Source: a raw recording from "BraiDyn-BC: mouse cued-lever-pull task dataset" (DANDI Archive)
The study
25 mice were imaged across the dorsal cortex over 15 sessions while water-restricted and head-fixed, learning to pull a lever after a tone for water. They were also imaged at rest and, after training, under anaesthesia with sensory stimuli. The collection was made to relate cortex-wide activity to movement and to behavioural change during learning.

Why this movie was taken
It is an awake resting-state recording made before the first training day, without tones or rewards; the lever was free to pull. Head-fixed female VG1-GC#99 (VGluT1-Cre::Ai162, 126 days) expresses GCaMP6s in excitatory neurons, imaged through the intact skull; the signal is population activity, not single cells. Olfactory bulbs top, visual cortex bottom, left hemisphere left. Left panel: blue-excited fluorescence, fixed contrast. Right: blue minus violet dF/F, brighter = more active, relative to each pixel's 25th percentile in the clip, -8.0% to +35.6%; some blood-flow signal may remain on vessels. Excerpt of 59.4 s, 199 frames, about 0.3 s apart, each averaging 9 raw frames. No scale. Lever pulls and licks were logged at 0.1-0.4 s and repeatedly from 44.9 s; load-sensor movement was high at 0-4, 30-34 and from 42 s.

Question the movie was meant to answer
How does activity across the dorsal cortex vary at rest, where, and does it relate to spontaneous movement?

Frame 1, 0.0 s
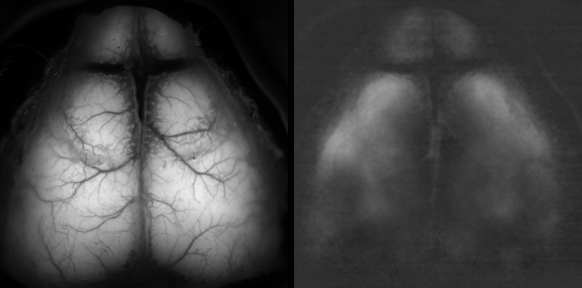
The dorsal cortex of this awake mouse is already active, most strongly in the frontolateral motor areas of both hemispheres. Its excitatory neurons carry GCaMP6s, which brightens as calcium enters during firing, so each patch sums the cell bodies, dendrites and axons of many cells, weighted toward the upper layers. From front to back lie the olfactory bulbs, the frontal motor areas, somatosensory cortex with its limb, mouth and whisker maps, and the visual areas, with retrosplenial cortex along the midline. Thalamic input, callosal links and arousal-related neuromodulators couple these areas, and in other mouse studies spontaneous movements drive much of the cortex-wide variation. With no tones or rewards, this recording asks how far that holds before training.

Calcium is raised in a nearly mirror-symmetric band running from frontal cortex back along the lateral edge, probably including anterolateral motor and orofacial sensorimotor territory. Weaker activity reaches more posterior somatosensory cortex, while retrosplenial and most visual cortex stay near baseline. The pull and licks logged at 0.1–0.4 s, within high body movement, fit this pattern. Because GCaMP6s rises and decays slowly, some of the signal probably reflects firing before the clip began. The thin midline streak follows vessels and may be residual blood-flow signal.

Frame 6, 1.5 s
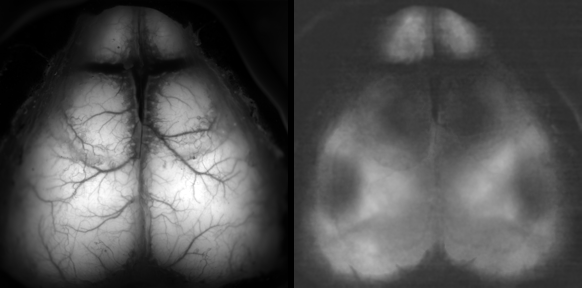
The active population has shifted from frontal motor cortex to the back of the brain while the mouse is still moving. Frontolateral calcium fades, falling fast between 0.6 and 0.9 s, and medial frontal cortex dips below its baseline before partly recovering at 1.5 s. Medial and posterior somatosensory cortex, and probably the adjoining parietal areas, brighten in both hemispheres from 0.3 s, dip slightly, and are strongest now. Visual cortex joins, more on the left. A lateral oval, probably part of whisker cortex, stays near baseline, so the response is widespread but selective.

An early motor phase followed by body feedback and arousal would fit this order, but with the body still moving and GCaMP6s slow, the frames cannot separate these causes. The olfactory bulbs climb steadily, perhaps as faster sniffing drives their mitral and tufted cells. The midline streak flares at 0.3 s and is gone by 0.6 s, supporting a vessel or motion residue.

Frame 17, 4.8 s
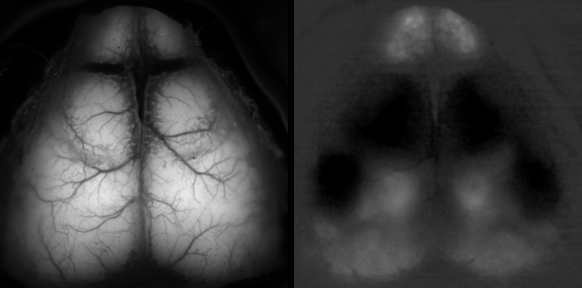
The cortex-wide active state peaks late in the movement bout and collapses as the bout ends, with the back of the brain switching off last. Somatosensory cortex surges at 1.8–2.1 s, reaching lateral frontal cortex, and dips at 2.4 s, when the frontal part is lost. Medial somatosensory cortex then climbs to about 30% above reference by 3.9 s, with visual cortex near 27%, while frontal motor cortex is already low. From 4.2 s, as logged movement drops, calcium falls almost everywhere. The medial signal shrinks to a rounded patch in each hemisphere, probably hindlimb-trunk somatosensory or adjoining parietal cortex, at about 8% by 4.8 s.

Frontal motor areas and the lateral ovals, probable whisker cortex, fall 4–8% below reference at 4.8 s. At least half of that depth comes from a slow rise in the violet reference, a blood-volume term: the blue-excited signal alone is only 1–4% low. So lost drive or inhibition may contribute, but the depth is not a measure of silenced firing. The frontal decline began before movement stopped, so stopping alone cannot explain it. The olfactory bulbs remain active, suggesting that their input, perhaps breathing-linked, is partly independent of body movement.

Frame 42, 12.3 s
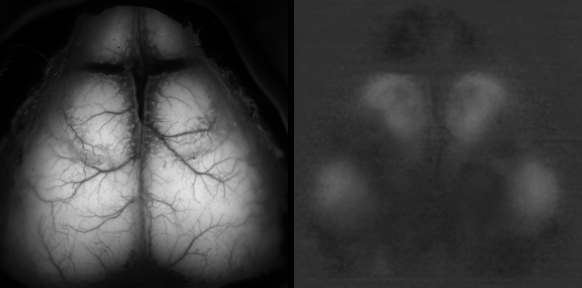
With logged body movement low, the cortex first sinks further and then regains spontaneous activity in a different set of areas, so its resting state is not silent. By 6.0 s the trough has spread across somatosensory cortex. Anterolateral motor cortex flashes on in both hemispheres at 6.3 s (about 12%), lapses at 6.9 s and then builds from 7.2 s to about 22% at 7.8–8.1 s, its strongest activity in the movie so far, with a weaker band along the probable mouth-face edge. Motor cortex is therefore most active here while the body is logged as still. Visual cortex joins briefly at 8.4–8.7 s, more on the left, and is low again at 9.9 s, when the probable whisker areas brighten and the frontal activity reaches further back toward the midline. This frontal and lateral pairing weakens but persists to 12.3 s.

Whisker somatosensory and motor cortex are known to be reciprocally connected, so this pairing may reflect whisking or facial movements the load sensor misses, or internally generated activity; without face video, neither can be chosen.

The olfactory bulbs drop to baseline by 6.0 s and later slightly below it, so their earlier persistence may have been a lagging after-effect of the movement bout rather than independence from it.

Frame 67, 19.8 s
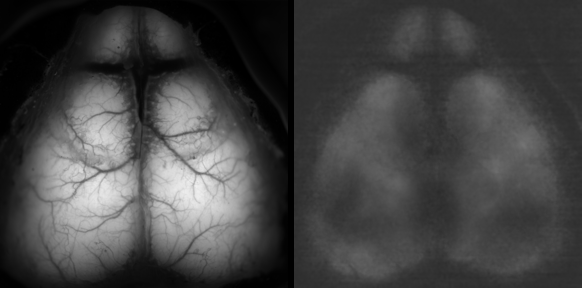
With logged movement still low, the cortex switches between networks rather than resting in one state. Medial frontal motor and probable whisker cortex are strongest together at 14.7 s (about 13% each), when posterior midline (probably retrosplenial) cortex joins weakly while visual and medial somatosensory areas sink, and both have weakened by 16.2 s. This supports their coupling, but only part of frontal cortex shares it: at 13.2–13.5 s activity concentrates in anterolateral motor cortex (about 20%) as the whisker areas dim.

At 16.5 and again at 17.4 s frontal activity extends back along the lateral edge, yet at 18.6 s the probable mouth-face somatosensory cortex falls about 5% below its reference on both sides. The fall is at least as large in the calcium-sensitive blue-excited signal alone, so withdrawn input or inhibition is a better explanation than the blood-flow correction.

At 19.5 s anterolateral motor cortex and the lateral edge activate, and by 19.8 s activity spreads back to lateral and medial somatosensory cortex, visual cortex and the olfactory bulbs while motor cortex stays on. The whisker areas are least raised and the midline stays near reference. This faintly repeats the opening order at a fraction of its size, so it probably reflects a small movement, sniffing or an arousal shift rather than a large bout.

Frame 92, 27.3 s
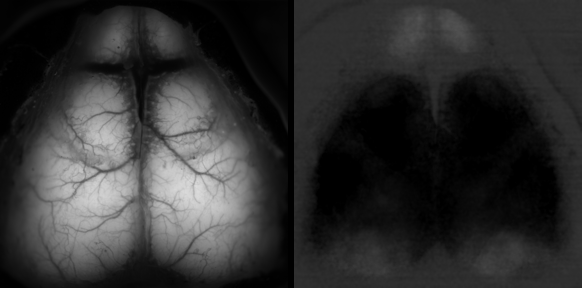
The resting cortex alternates between opposing networks, then drops into its deepest, most widespread low state so far, without a logged movement bout. Anterolateral motor cortex brightens at 21.0 s, and frontal and whisker cortex are weakly active at 22.2 s while visual cortex sinks. Their joint peak comes at 22.8 s, when anterolateral motor cortex reaches about 18% and probable whisker cortex about 11%; it spreads backward at 23.1 s and is mostly gone by 23.4 s. Most of the cortex is low by 24.9 s, before a smaller frontolateral pulse at 25.5–25.8 s.

At 26.1 s activity rebounds broadly, and at 26.4–26.7 s visual cortex is left active largely on its own, at about 18% on both sides. Visual cortex can therefore switch on without body movement or the rest of the posterior network; changes in gaze, pupil or arousal could do this, but none was recorded.

By 27.3 s motor and somatosensory cortex fall to the bottom of the range while visual cortex is back near reference. The calcium-sensitive signal falls as far on its own, so blood-flow correction does not create this low. Synchronized pausing of excitatory neurons, as in quiet wakefulness in other mice, could explain it.

The olfactory bulbs rise twice, at 23.1 s and again from 26.1 to 27.3 s, each time just after or with a broad cortical activation. Sniffing or a brief arousal shift could link them.

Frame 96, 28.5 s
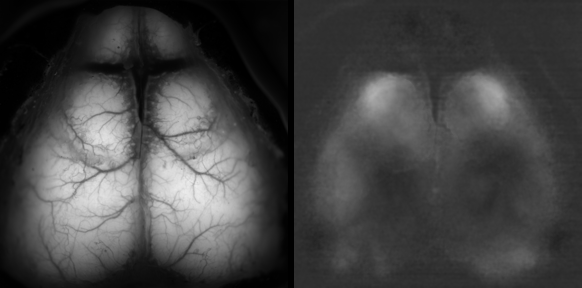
The cortex leaves its deep low almost at once, and frontal motor areas lead the recovery. Within 0.3 s anterolateral motor cortex is strongly active in both hemispheres, at about 15%, with weaker activity along the lateral edge, probably mouth-face cortex. Callosal links or shared thalamic drive could keep the two sides in step. So the low was a brief pause rather than a lasting state, and rebound from synchronized silence is a plausible trigger. The violet reference barely moves during the swing and the brain does not shift in the image, so a real calcium change is the simplest reading.

By 28.2 s frontal activity spreads toward the midline while medial somatosensory cortex stays low, and by 28.5 s it reaches probable whisker cortex, more clearly on the left. Visual cortex fades, the left side first. The olfactory bulbs lose their raised signal by 28.2 s, again moving opposite to frontal cortex. Logged movement is still low, so this frontal–whisker pattern may be internally generated, or reflect unlogged facial movement.

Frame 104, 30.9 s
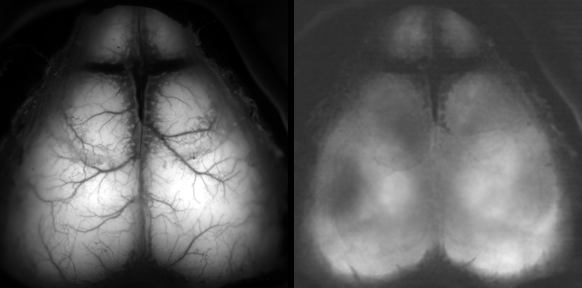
The cortex enters a second movement-linked active state, in which somatosensory, parietal and visual cortex ignite together just after a frontal pulse. First the frontal–whisker pattern fades: visual cortex brightens briefly on both sides at 28.8 s, anterolateral motor cortex pulses once more at 29.1 s, and by 29.7 s only weak, diffuse activity remains. As logged movement becomes high at about 30 s, calcium rises slightly along the frontolateral band, dips at 30.3 s, and reaches about 15% in anterolateral motor cortex at 30.6 s. Within another 0.3 s, somatosensory, parietal and visual cortex jump to about 25%, while frontal motor cortex drops back to about 8%.

This repeats the opening order, here without a logged pull or lick, so the sequence does not require either. But the frontal pulse is no larger than several that came and went during stillness with no bout behind them, so it may be coincidental rather than motor drive; timing this coarse cannot show whether frontal firing precedes movement. The right somatosensory response is broader, while left probable whisker cortex rises only half as much as the right, perhaps reflecting uneven posture or limb use. The olfactory bulbs climb from just below baseline with the surge, again suggesting sniffing or arousal linked to movement.

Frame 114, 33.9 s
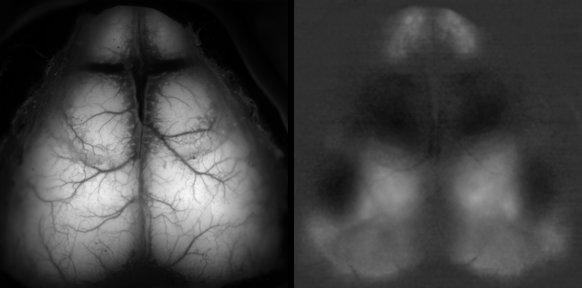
While the mouse keeps moving, somatosensory cortex gives a second, more focal surge with no leading frontal phase. The first surge peaks at 31.2 s, about 30% in both medial somatosensory and visual cortex, and ebbs by 31.8 s. By 32.1–32.4 s frontal motor cortex is slightly below reference and probable whisker cortex is back near it in both hemispheres. Medial somatosensory cortex, probably hindlimb-trunk territory, then climbs steeply to its strongest level so far, about 36%, at 33.0–33.3 s, spreading further sideways on the right; visual cortex is also high, near 25%. This weakens the idea of a fixed front-to-back sequence and fits touch and posture feedback from a limb or trunk movement, though arousal could add to it.

The right whisker area recovers partly with the surge while the left stays near reference, so the asymmetry noted at 30.9 s recurs; inhibition or reduced whisker input could explain the weak left side. By 33.9 s the medial signal has halved, to about 17%, and frontal cortex is slightly low again. Halving in 0.6 s is within GCaMP6s decay measured in mouse cortical neurons (half-decay about 0.4–0.65 s; PMC4177405), so input need only stop abruptly. The olfactory bulbs peak around 31.5–32.4 s and still stand at about 8% at 33.9 s, consistent with sniffing.

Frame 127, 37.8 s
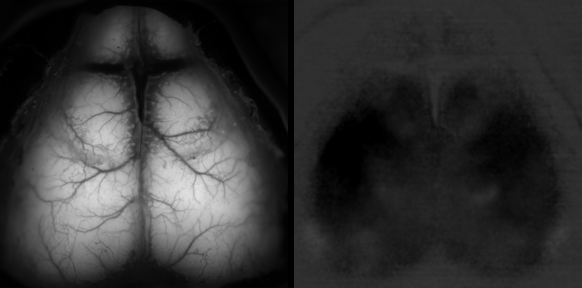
The movement-linked state shuts down as logged movement drops, but somatosensory cortex fires up once more before most of the cortex goes low. Medial somatosensory cortex still holds about 17% at 34.2 s and fades slowly. Frontal motor and probable whisker cortex deepen first, from 34.5 s, and at 34.8 s the low fills both frontal lobes and runs along the frontolateral edge, 5–8% below reference. Most of that depth is present in the calcium-sensitive signal alone, so neuronal quieting is its likely main source.

At 35.7–36.0 s medial somatosensory cortex rebounds to about 20%, with weaker visual cortex and olfactory bulbs, on both sides without high logged movement. This resembles the small somatosensory–visual events at 20.4 and 26.1 s but is about three times larger, and probably reflects a recurring arousal or sniffing state, or a posture change. By 36.6 s it is largely gone and the frontolateral low returns.

Anterolateral motor cortex pulses alone at 36.9 s, to about 11%, and lapses by 37.2 s. The low then deepens laterally by 37.8 s, more on the left. Only a faint medial remnant persists on the right, and the bulbs are back near baseline. Withdrawn drive or inhibition could hold these areas down.

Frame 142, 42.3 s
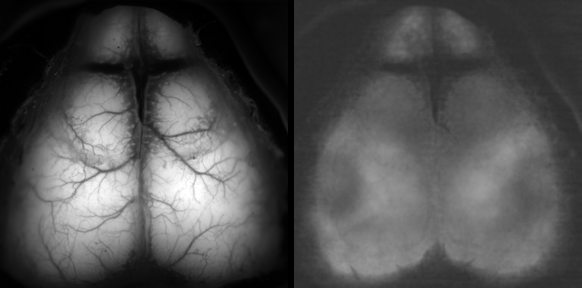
The cortex again leaves a deep low through frontal motor areas, then enters a third movement-linked active state. At 38.1 s anterolateral motor cortex is already strongly active on both sides, with probable whisker cortex beside it, and it reaches about 19% at 38.7 s with weaker mouth-face activity, while medial somatosensory cortex stays near or below reference. This repeats the recovery at 27–28 s, strengthening the case for rebound from a synchronized pause. The activity fades in steps as visual cortex sinks, and at 40.8–41.1 s frontal motor and probable whisker cortex brighten together, to about 12% and 10%, again without high logged movement.

This pairing is already declining along the frontolateral band at 41.4 s and weak at 41.7 s. At 42.0 s, as logged movement becomes high, frontal and somatosensory cortex rise together, and by 42.3 s somatosensory, parietal and visual cortex surge, while frontal cortex and probable whisker areas respond less. So no sustained frontal activation leads into this bout. Motor preparation is possible, but the larger frontal activity at 38.7 s was not promptly followed by a bout. The olfactory bulbs jump from slightly below baseline with the surge, consistent with sniffing or arousal.

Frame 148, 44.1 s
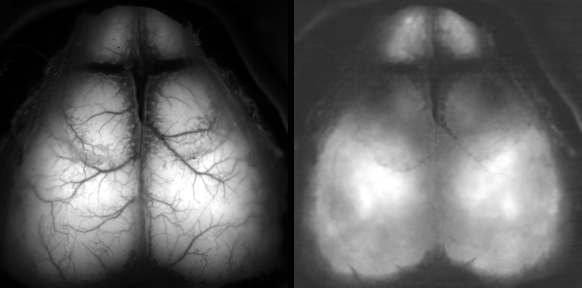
Sustained movement now drives the somatosensory network hard while frontal motor cortex drops out. Somatosensory cortex climbs in two steps: it brightens to 42.9 s, eases slightly through 43.5 s, then surges on both sides to near the top of the range at 44.1 s. Visual cortex stays raised, at 20–25%. Separate movements sending touch and posture feedback could produce the steps, with arousal sustaining the plateau and slow GCaMP6s decay letting the signals add up.

Lateral frontal cortex falls to about its reference level by 43.5 s, and only its medial part partly recovers. The probable whisker areas dim at 43.2–43.5 s, then fill in on both sides by 44.1 s, so their exclusion from movement-linked activity is not fixed; whisking or released inhibition could explain this. The olfactory bulbs hold near 7% through 42.9 s, then double by 43.2–43.5 s and stay high, lagging the first cortical step, consistent with sniffing. All this precedes the pulls and licks logged from 44.9 s, so neither is needed for the surge.

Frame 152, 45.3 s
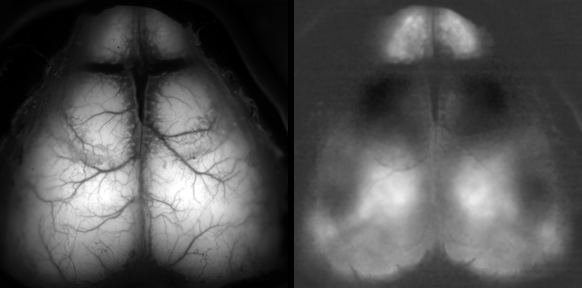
The movement-linked state narrows to a medial somatosensory core while frontal motor cortex weakens further, even as the mouse makes a brief pull and lick at 44.9 s. The lateral cortex lets go first: the probable whisker areas dim from 44.4 s and fall to about 5% by 45.3 s, so their filling-in was brief. Probable mouth-face cortex fades too, while the medial patch, probably hindlimb-trunk and adjoining parietal cortex, shrinks but stays near 30%, consistent with continuing limb and posture feedback.

Anterolateral motor cortex sinks from 44.7 s and reads about 4% below reference at 45.3 s. Nearly half of its fall since 44.1 s comes from a slow rise in the violet reference, a blood-volume term; the blue-excited signal ends only about 1% low. So this frontal area is not driven up by the pull and lick, but strong suppression is not shown. In other mice it contains many neurons active around spontaneous licking (PMC10255067), so sparse or balanced firing could be hidden in the population average.

A small posterolateral patch, possibly auditory or lateral visual cortex, rises to about 14% on both sides as its surroundings fade. The olfactory bulbs remain high, consistent with sniffing.

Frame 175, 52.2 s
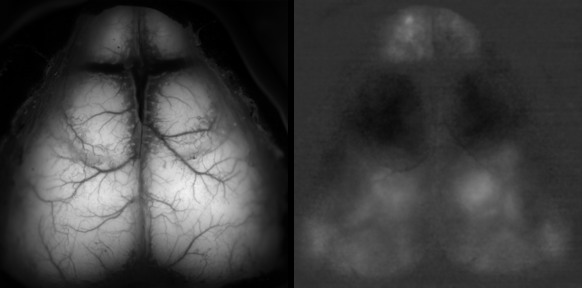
During sustained movement, somatosensory cortex shifts its activity across the body map as pulling and licking start and stop, before most of the cortex falls low. As pulls and licks resume at about 46 s, activity fills the lateral and probable whisker areas, and the olfactory bulbs reach their highest level of the recording so far, about 33% at 46.5 s, consistent with sniffing. The medial core halves by 47.1 s, while probable forelimb cortex stays active, more focally on the left, near 30% at 47.7 s. Contact feedback from the paw on the lever could explain this, with licking or whisking adding lateral input.

Visual cortex peaks at 49.2–49.5 s, just before the medial core, probably hindlimb-trunk, surges again to about 32% at 49.8 s; medial frontal cortex rises briefly too. The lateral areas let go by 50.1 s, after licking stops at 49.3 s, and partly return with the isolated pull and lick at 51.2 s. By 52.2 s only weak medial and posterolateral patches remain, frontal motor cortex is slightly low, and the bulbs have dimmed, more on the right.

This collapse falls in a gap without pulls or licks, as body movement drops toward its session average, so loss of movement-related input is the simplest explanation; adaptation or falling arousal could add to it.

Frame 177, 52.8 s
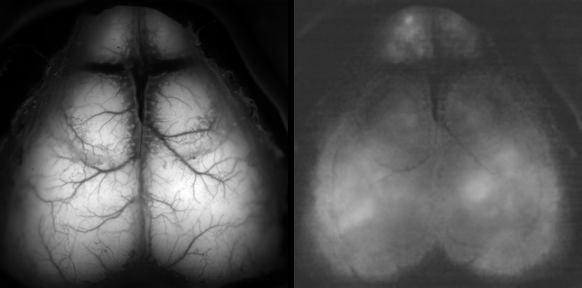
The cortex leaves its low within 0.6 s as pulling and licking resume, and this time somatosensory cortex leads while frontal motor cortex only catches up. By 52.5 s, when a pull and a lick bout are logged, calcium rises across lateral somatosensory and visual cortex, and the frontal low is lifted. By 52.8 s the lateral areas, including probable whisker cortex, fill in strongly on both sides, whereas frontal cortex is only slightly raised, mostly medially. The recoveries near 28 and 38 s began in anterolateral motor cortex with logged movement low, so rebound from a pause does not have one fixed route. Touch and movement input from the mouth, whiskers and paw probably drives this one.

The hemispheres differ: an oblique patch, probably posterior whisker cortex, is strongest on the left, while the medial core persists on the right as its left counterpart blends in. Whisking plus uneven limb feedback could explain this. The olfactory bulbs rise by only a few per cent and stay weaker on the right, so this surge does not require a matching bulb response. A midline vessel flare at 52.5 s shows some vascular residue, but the violet reference changes little, so most of the cortical rise is probably calcium.

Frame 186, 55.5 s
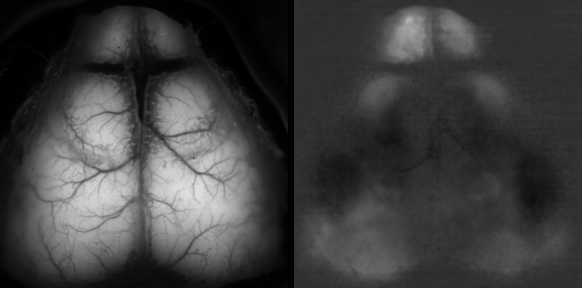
The movement-linked state breaks up as licking and pulling stop: somatosensory cortex peaks twice, then falls low while anterolateral motor cortex stays mildly active. Lateral somatosensory cortex is strongest at 53.4 s, led by the left oblique patch, and ebbs by 54.0 s. At 54.3–54.6 s that patch surges again while the right medial core recovers only partly, so the left bias persists, consistent with uneven whisker or limb input.

The right probable whisker area is already dimming at 54.6 s, when licks and pulls end; the left follows, and both are slightly below reference by 55.5 s. Loss of contact input is a simple explanation. Visual cortex fades more slowly. Anterolateral motor cortex stands out from 55.2 s and reaches about 6% on both sides without its usual whisker partner, so the two can be driven separately. No licks are logged then, so rebound or preparation is likelier than licking drive.

The left olfactory bulb brightens alongside it, to about 17% against 11% on the right, perhaps with sniffing, so the bulbs' opposition to frontal cortex noted at 28.5 s is not a rule.

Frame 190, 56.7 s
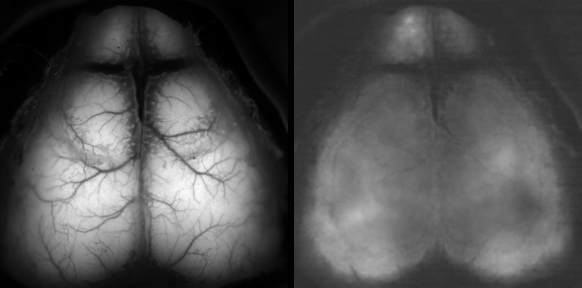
The cortex leaves its low almost in one step as the mouse pulls and licks again, after anterolateral motor cortex has already weakened. That motor activity declines at 55.8 s, as the low spreads across lateral and frontal somatosensory cortex, and is only about 3% at 56.1 s. So it did not build into the recovery, which weakens the idea of a frontal rebound here.

At 56.4 s calcium signal rises by roughly 5–12% over both hemispheres, including the midline areas, close to the pull logged at 56.5 s and lick at 56.6 s. Arousal input could recruit cortex this broadly, with contact feedback adding to it. The violet reference also steps up, but by only about a fifth as much as the calcium-sensitive signal and it has been subtracted, and the brain does not shift, so most of the jump is probably neuronal.

The regional pattern adds detail. Visual cortex is already raised before the jump and brightens further. By 56.7 s the left oblique patch, probably posterior whisker cortex, flares again, while the right side favours a more anterior patch, perhaps forelimb or mouth cortex, and its whisker area stays dimmer. Uneven whisker or limb feedback remains plausible. The right olfactory bulb stays at about half the left and dims slightly, so the bulbs do not simply follow the cortex-wide state.

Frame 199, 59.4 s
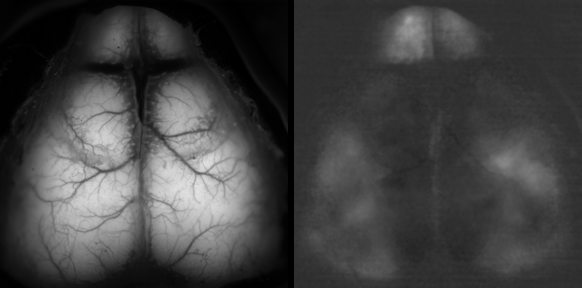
Somatosensory cortex shifts its activity forward and outward along the body map as licking and pulling resume, then most of the cortex drops low. The even rise noted at 56.7 s is down by about a third at 57.0 s, in a gap between licks, a fall GCaMP6s decay can follow (PMC4177405). The left oblique patch and visual cortex outlast it.

By 57.6 s, just after licks and pulls restart, lateral somatosensory cortex is strongly active on both sides, peaking in the front of the probable whisker area on the left and just ahead of it, toward mouth-face cortex, on the right. It spreads inward, perhaps into forelimb cortex, through 58.8 s, strongest on the right, while part of the right whisker area stays dimmer and midline cortex low. Licking, whisking and paw feedback could explain this. By 59.4 s the signal falls abruptly although licks and pulls are still logged, so contact does not by itself sustain it; the right oblique band and fainter left patches persist. The left olfactory bulb stays high, so the bulbs partly dissociate from cortex.

Across the clip, medial somatosensory cortex tracks logged movement closely (r about 0.9 in 2 s averages), with visual cortex and the bulbs near 0.8, while anterolateral motor cortex runs the other way (r about -0.6). Frontal–whisker pairing marks stillness, although probable whisker cortex is in fact more active during movement.

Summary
The dorsal cortex behaves as a set of coupled, mostly mirror-symmetric networks, probably coordinated by thalamic input, callosal links and neuromodulators. GCaMP6s reports their summed excitatory activity, with a slow decay. Frontolateral motor cortex is active at 0.0 s during movement, then somatosensory and visual areas take over, peak at 3.9 s and fade by 4.8 s. With logged movement low, anterolateral motor cortex pulses repeatedly (6.3, 8.1, 13.2, 22.8 s), often with probable whisker cortex (9.9, 14.7, 22.8 s), and gives way to small somatosensory–visual events (19.8, 26.1 s) and one mainly visual event (26.4–26.7 s). Deep lows at 27.3 and 37.8 s are followed by anterolateral motor activation. In the second and third bouts somatosensory, parietal and visual cortex ignite together (30.9, 42.3 s). During sustained movement, medial somatosensory cortex peaks repeatedly (33.3, 44.1, 50.4 s) while frontal cortex weakens. From 46 s, lateral somatosensory activity rises when pulls and licks resume (about 46, 52.5, 56.4, 57.6 s) and falls in most gaps (50.1, 52.2, 55.5 s). Remnants persist at 59.4 s, strongest on the right.

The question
The movie answers this partly. Resting activity varies across the whole dorsal cortex within seconds, mostly bilaterally, between frontal–whisker and somatosensory–visual patterns (14.7, 19.8, 44.1 s). Movement is clearly related: in 2 s averages logged movement follows medial somatosensory cortex (r about 0.9), visual cortex and the olfactory bulbs (about 0.8), and a positive relation holds in the dataset's other four awake clips examined. Anterolateral motor cortex is more active in stillness (r about -0.6), but that sign differs between recordings. Frontal activity needs no logged bout (8.1, 38.7 s), nor does somatosensory–visual activity (26.4, 36.0 s), and cortex can fall while licks and pulls continue (59.4 s). Logged movement therefore explains much of the posterior variation but little of the frontal pulsing. One mouse, three bouts and no face video prevent causal conclusions. The fast swings are mostly in the calcium-sensitive signal, without image shift, but blood volume shapes slower frontal lows.

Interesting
1. Anterolateral motor cortex is most active while the body is logged as still (about 22% at 8.1 s) and weak during sustained movement. Much of its apparent fall below reference (4.8, 45.3, 52.2 s) comes from the violet correction, so the loss of activity is likely but its depth is not. Record frontal interneurons and excitatory cells electrically during stillness and movement, with face video and separate blood-volume measurement.

2. The olfactory bulbs are nearly matched until about 50 s, then the left becomes about 4–6% brighter (52.2, 55.5, 59.4 s), also before blood-flow correction. Unequal nasal airflow could drive this. I am fairly sure of the asymmetry, but not of its neural origin. Measure airflow in each nostril and block one side.

3. Anterolateral motor cortex leads most exits from quiet lows (6.3, 25.5, 27.6, 36.9, 38.1 s), but somatosensory cortex leads at 52.5 s, with a pull and lick. It may initiate recovery during quiet, while sensory input takes over during movement; but it is active so often at rest that it could lead by chance. Test many lows with pupil and face video, then silence this area optogenetically.

